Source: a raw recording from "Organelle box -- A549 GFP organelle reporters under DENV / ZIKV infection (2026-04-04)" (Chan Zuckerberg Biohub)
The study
The archive filmed live A549 human lung adenocarcinoma cells, each well carrying one GFP-tagged organelle marker, under three conditions with one well each per marker set: uninfected, dengue virus and Zika virus. The collection allows organelle appearance and cell state to be compared across conditions over time.

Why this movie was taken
It is one of 8 fields from dengue well C2; fields of one well may overlap and are not independent replicates. Left: GFP-tagged NCLN, a marker for endoplasmic reticulum, as a maximum projection that may not span the cells' whole depth, reduced in size, gamma 0.7; the brightest parts can saturate. Right: label-free phase, one plane, reconstructed from brightfield. No channel reports which cells are infected. Spinning-disk confocal, 0.352 µm per pixel. Five frames at 0, 6, 12, 18 and 24 h after the first frame; filming began a few hours after virus was added, exact delay and dose not given. Cells can move, divide or detach unseen between frames. No correction for bleaching, drift or focus. Companion movies show Zika (C3) and uninfected (C1) wells at the same contrast.

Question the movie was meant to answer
Over 24 h in a dengue-exposed well, what happens, if anything, to the ER marker's distribution and brightness and to the cells' shape and number?

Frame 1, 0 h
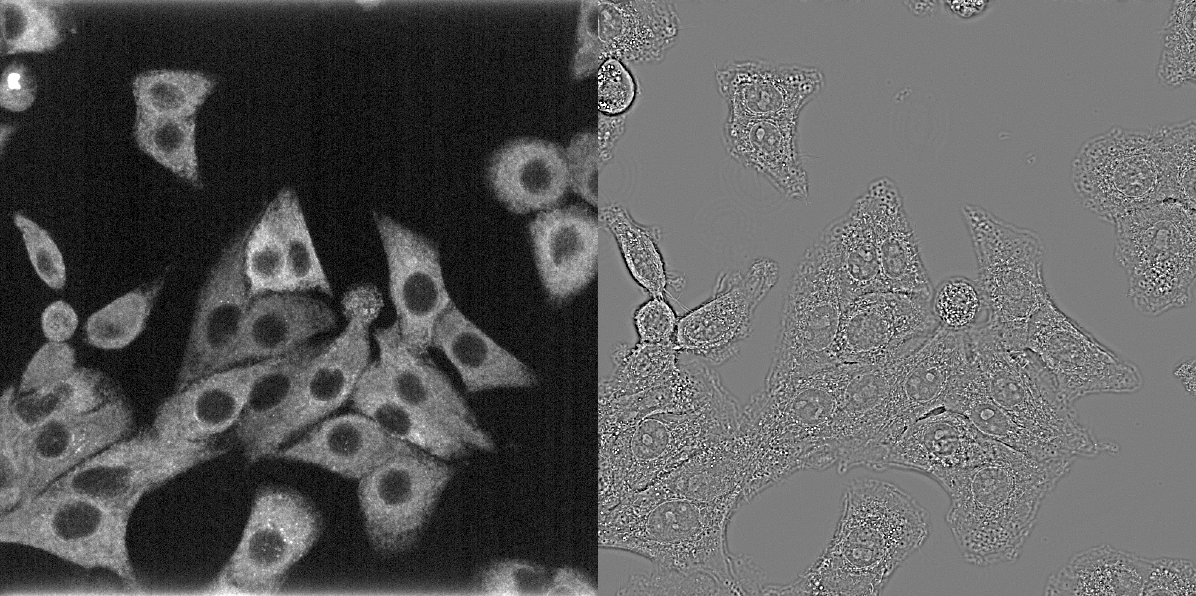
The A549 cells still show a broadly distributed ER, with no obvious sign of virus-driven remodelling. NCLN (nicalin) is an ER membrane protein which, in other work, partners with NOMO and TMEM147 at the Sec61 translocon, where ribosomes insert multi-spanning membrane proteins [PMC7505659]. Dengue makes exactly such a protein: its RNA is translated at the ER into one membrane-threaded polyprotein, which in other work needs ER insertion factors such as the EMC [PMC6756788], although a need for NCLN itself is only a guess. Viral proteins then gather ER membrane into replication compartments, often near the nucleus [PMC10754076]. The movie tests whether that takeover visibly shifts NCLN or harms the cells, although no signal here identifies infected ones.

NCLN fills the cytoplasm as a fine haze, spares the nuclei and outlines some with a faint rim, as expected for ER continuous with the nuclear envelope. Expression or cell thickness probably explains why neighbours differ in brightness. A few cells hold small NCLN-rich puncta beside the nucleus; these could be dense ER, aggregates or autofluorescent lysosomes, and are not evidence of infection.

Most cells are spread and adherent, with nucleoli visible in phase, forming a loose island with open space to grow into. A few are rounded, one containing a very bright clump at the field's edge; they could be dividing, poorly attached or dying, which one frame cannot separate.

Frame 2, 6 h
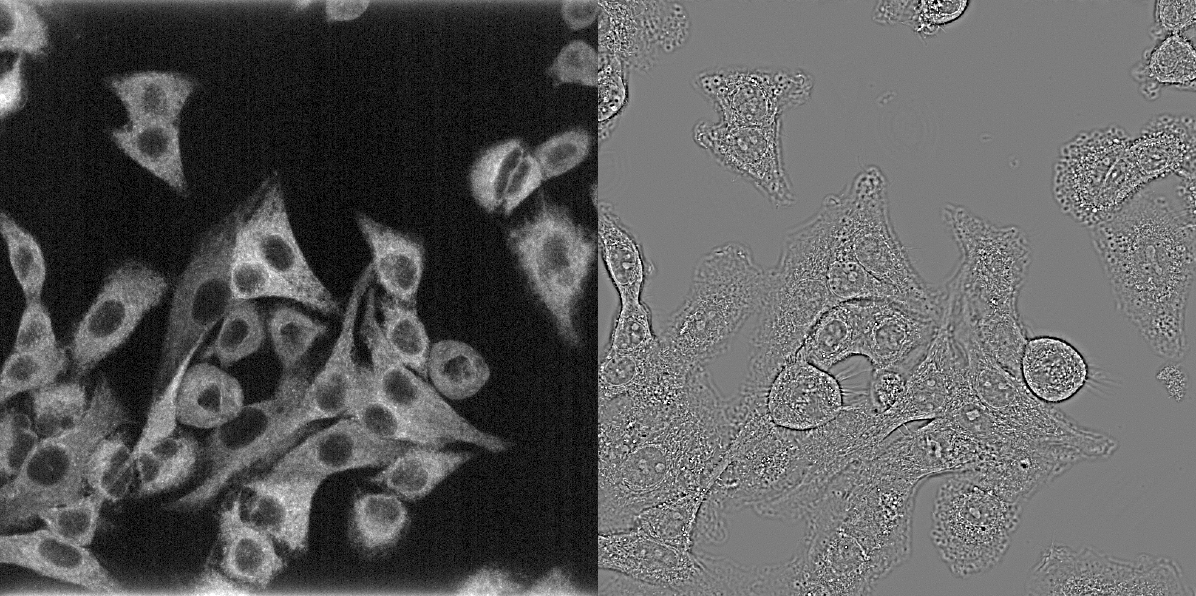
The cells are still cycling and migrating, so six more hours after dengue exposure have not visibly stopped growth. Two cells have rounded up in phase, with thin retraction fibres still tethering at least one of them. Their NCLN-marked ER forms a thick ring around a small, irregular clear centre, as expected in mitosis, when ER is pushed away from the chromosomes and spindle. Several close pairs, some with flattened nuclei facing each other across a thin ER-marked border, are probably new daughters. More, smaller cells now crowd the island, which fits division, although cells crossing the field edge also affect the count.

Most interphase cells keep a diffuse ER around dark nuclei, with no consistent brightening or perinuclear massing. Perinuclear puncta look less prominent, which weakens any case for them as growing viral structures, though focus could contribute. A small granular body in the island lacks clear NCLN signal and may be a dead-cell remnant, possibly of the rounded cell seen nearby earlier.

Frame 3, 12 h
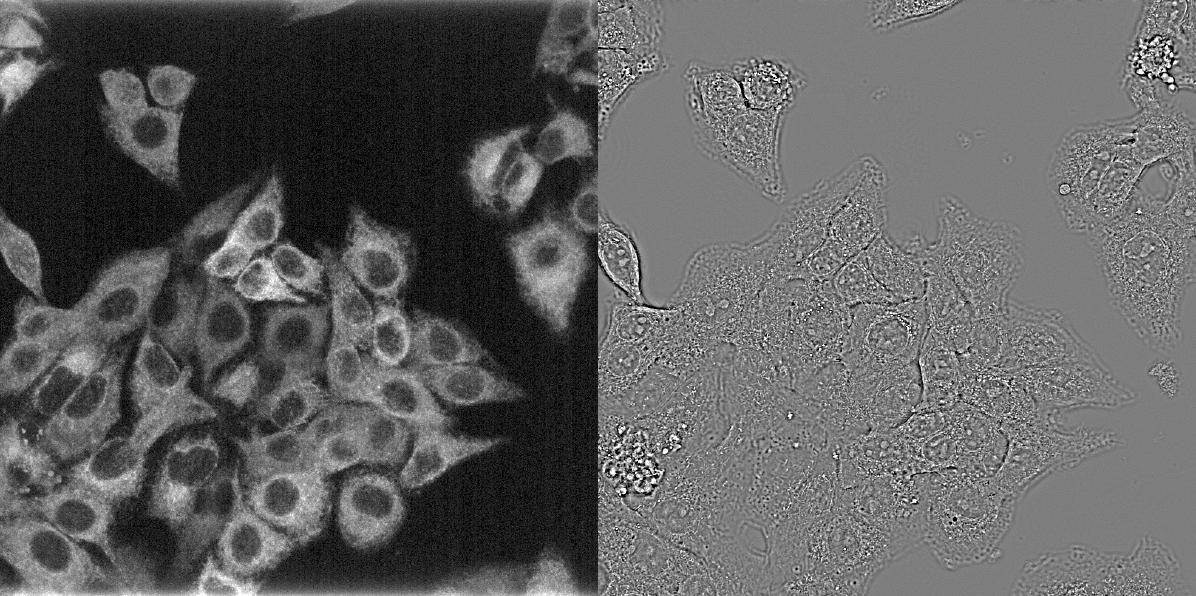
The culture is still growing, but a little cell damage is now visible. Neither rounded cell from 6 h remains round. Beside the right-hand one's former position lie two smaller, spread cells, probably its daughters, which supports the mitosis reading. The isolated upper pair has become a trio: two small, thick cells face each other across a gap above a larger one, as expected of daughters that have not yet flattened. The granular, refractile rim on one of them fits a rounded, living cell, since it keeps an NCLN-filled cytoplasm and a nucleus. Proliferation and spreading have closed most gaps in the island.

Refractile masses that look like dying cells have appeared at two other sites in phase. At the left edge, one overlies a patch where NCLN is uneven and punctate, suggesting a dying cell or blebs on its neighbours. The other lies at the upper right margin, near cells that were rounded at 6 h; NCLN there is patchy but not broken into bright lumps. Dengue injury or ordinary cell death could produce either.

Most ER remains diffuse. Two cells or close pairs concentrate NCLN into a patch about 10 µm across beside large or indented nuclei. In other work flaviviruses, dengue included, gather ER next to the nucleus [PMC10754076], so viral remodelling is possible. Some uninfected cells show similar caps at this time, so post-mitotic ER packing or greater cell thickness could explain them.

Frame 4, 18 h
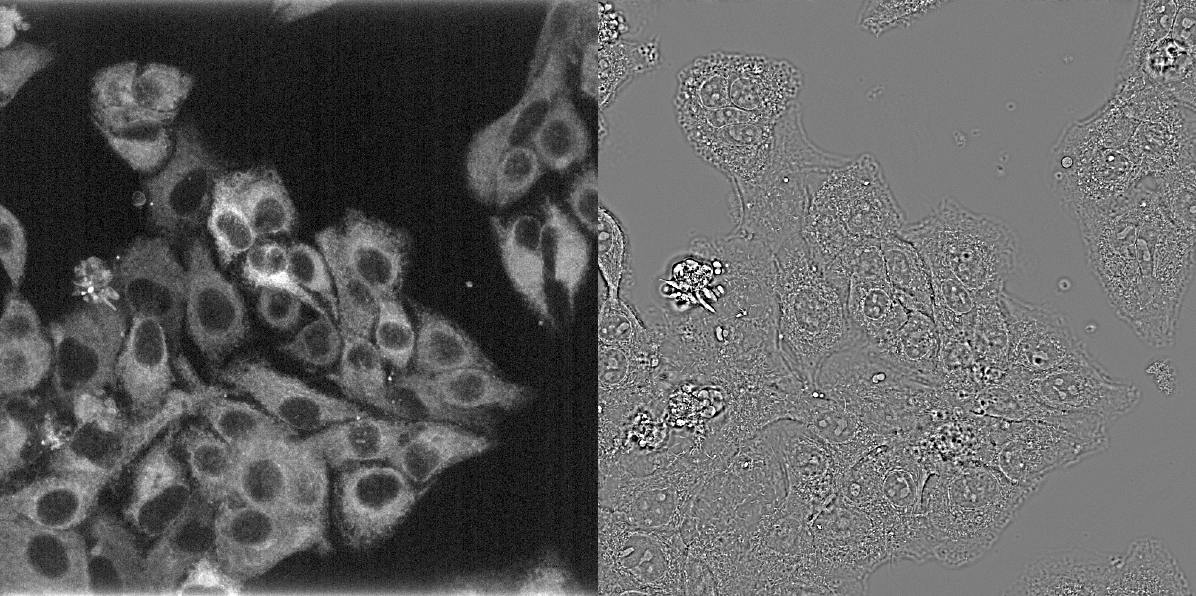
Cell death is now clearer, but it claims only a few cells while the island keeps spreading. At the island's upper left edge a newly visible body has broken into NCLN-containing lobes and finger-like projections, refractile in phase and without a recognisable nucleus. This looks like apoptotic fragmentation, with ER packaged into blebs. A second lobed, NCLN-bright, refractile body sits at the field's upper left corner, where spread, bright cells lay at 12 h. Two granular masses, each with lumpy NCLN, lie near the site of the 12 h left-edge mass; they may be its remains, moved or split, and one sits against an intact neighbour's nucleus. A fainter mass persists at the upper right. Dengue can trigger apoptosis, but crowding or background death could too.

Division continues alongside. The upper trio has become a tight group of four nuclei and has lost its refractile rim, as expected if the two upper daughters flattened and the larger cell then divided. On the right, a large cell with one nucleus at 12 h has become a close pair whose nuclei face each other, with dense NCLN on their outer sides; this is probably post-mitotic ER packing. A thinly spread, NCLN-dim cell now links the upper group to the island.

Most surviving cells keep diffuse ER, and the brightest remain in the same local cluster, which favours stable expression differences over spreading viral remodelling. One of them has a paired or lobed nucleus divided by NCLN, perhaps from recent or faulty division.

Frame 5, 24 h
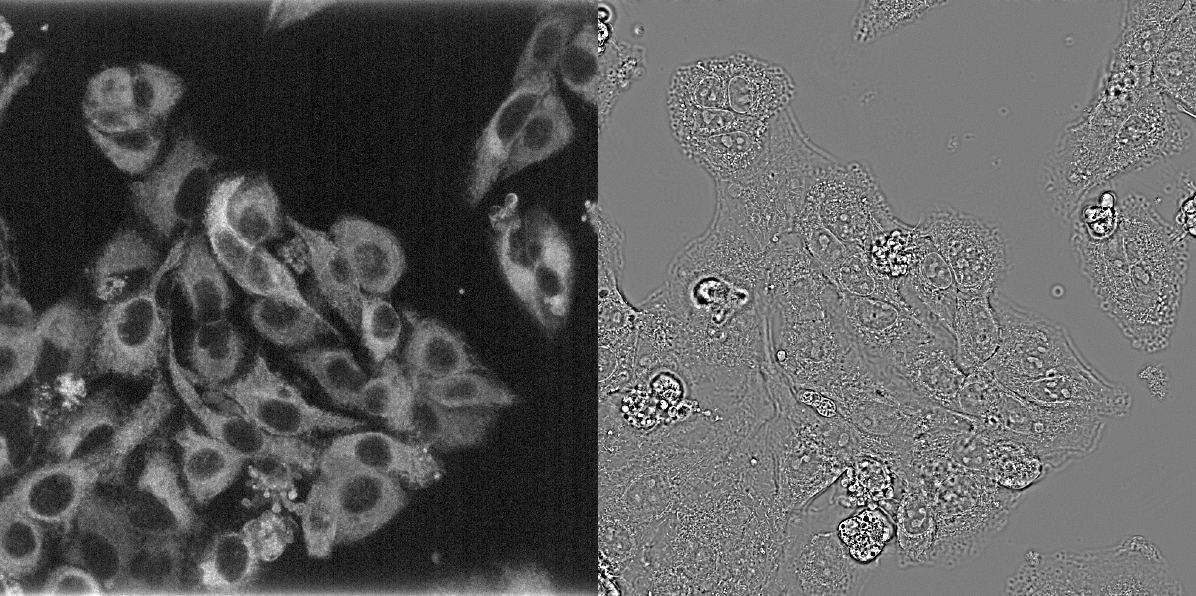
Cell death now appears at many more sites, and the island's expansion has stalled. Where broad, flat cells with intact nuclei lay in the lower island at 18 h, one body has now broken into NCLN-filled blebs and another is a rounded, granular mass, so those cells probably died within six hours. Similar lumpy or blebbing bodies appear at the lower right margin, beside the bright NCLN cluster, against the right-hand pair and at the right edge. Blebs that keep ER membrane fit apoptosis. The older upper-left body has shrunk to less than half its area in phase and dimmed in NCLN, perhaps through shedding or uptake by a neighbour.

Division probably continues: where one large cell lay, two nuclei now face each other across a thin NCLN border. Yet cells cover about two thirds of the field, as at 18 h, whereas in three uninfected fields cover grew by 3 to 8 points in the same six hours. Losses now seem to offset spreading and division.

Most survivors keep diffuse ER and clear nuclei, without general brightening. NCLN is dense beside the nuclei of the right-hand pair and a few other cells, but it reorganises most strikingly in dying ones. Refractile dying material increases over the day here and in two other dengue fields, but not consistently in the uninfected ones. Late dengue cytotoxicity is therefore a reasonable explanation, although one well per condition and no infection marker leave it unproven.

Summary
NCLN marks the ER, where dengue RNA is translated and where, in other work, the virus gathers membrane into replication compartments, often beside the nucleus [PMC10754076]. At 0 h, the A549 cells hold NCLN as a diffuse cytoplasmic network around dark nuclei. At 6 h, two cells have rounded, with NCLN ringing a clear centre, as expected in mitosis. By 12 h neither is rounded, and smaller spread cells, probably daughters, lie beside one former site. The upper pair becomes three cells by 12 h and four by 18 h. The island fills most of its gaps between 0 and 12 h, joins the upper group by 18 h, then stops expanding.

Damage rises alongside growth. Refractile masses that look like dying cells appear at two sites by 12 h. At 18 h, lobed NCLN-containing bodies suggest apoptosis. By 24 h, dying or dead bodies lie in the lower island, at its margin, beside the bright NCLN cluster and against the right-hand cells. Most survivors still have diffuse ER. Growth leads early, death catches up by 24 h, and ER reorganises most clearly in dividing and dying cells.

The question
The movie answers this partly. Most surviving cells show no consistent NCLN redistribution. Mean NCLN brightness falls by about 16% over 24 h, but it also falls by 8 to 13% in three uninfected fields, so the dimming is not evidence of infection. A few cells concentrate NCLN beside nuclei from 12 h. Such patches become more common in this and two other dengue fields but change little in the uninfected ones, so viral ER remodelling in a minority is possible; recent division and cell thickness also produce them. Clear departures are the mitotic rings (6 h) and lumpy or blebbed ER in dying cells (12 to 24 h).

Visible nuclei rise from about 30 at 0 h to about 50 at 12 h, with no clear gain by 24 h; movement, drift and overlap make these counts approximate. Cells cover about 52% of the field at 0 h, 65% at 18 h and 66% at 24 h, while uninfected fields keep filling. Refractile material in phase nearly triples here and at least doubles in the two other dengue fields, but halves in two uninfected fields and rises by about a third in another. Dengue cytotoxicity fits this contrast, but there is one well per condition and no infection marker.

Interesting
1. Cells in one cluster stay brighter than neighbours: a bright pair at 0 h is followed by about four bright cells at 12 h, and bright cells remain there at 24 h. Daughters may inherit NCLN abundance. Confidence is moderate; frequent imaging with lineage tracking would test it.

2. The fragmented body at the upper left shrinks to less than half its area between 18 and 24 h while lying against living cells. A neighbour may be engulfing it, as epithelial cells can do in other work. Confidence is low, since shedding would look similar. Z-stacks with a membrane dye and a pH-sensitive label on dying cells could show uptake.

3. The large right-hand cell has one nucleus until 12 h and is a close pair at 18 h, with dense NCLN beside its nuclei that persists at 24 h, next to a blebbed body. Its origin favours ER packing after division, but viral remodelling or stress could keep the ER dense. Confidence is low. Staining the same cells for dengue NS3 or double-stranded RNA, with a volume marker, would separate these.

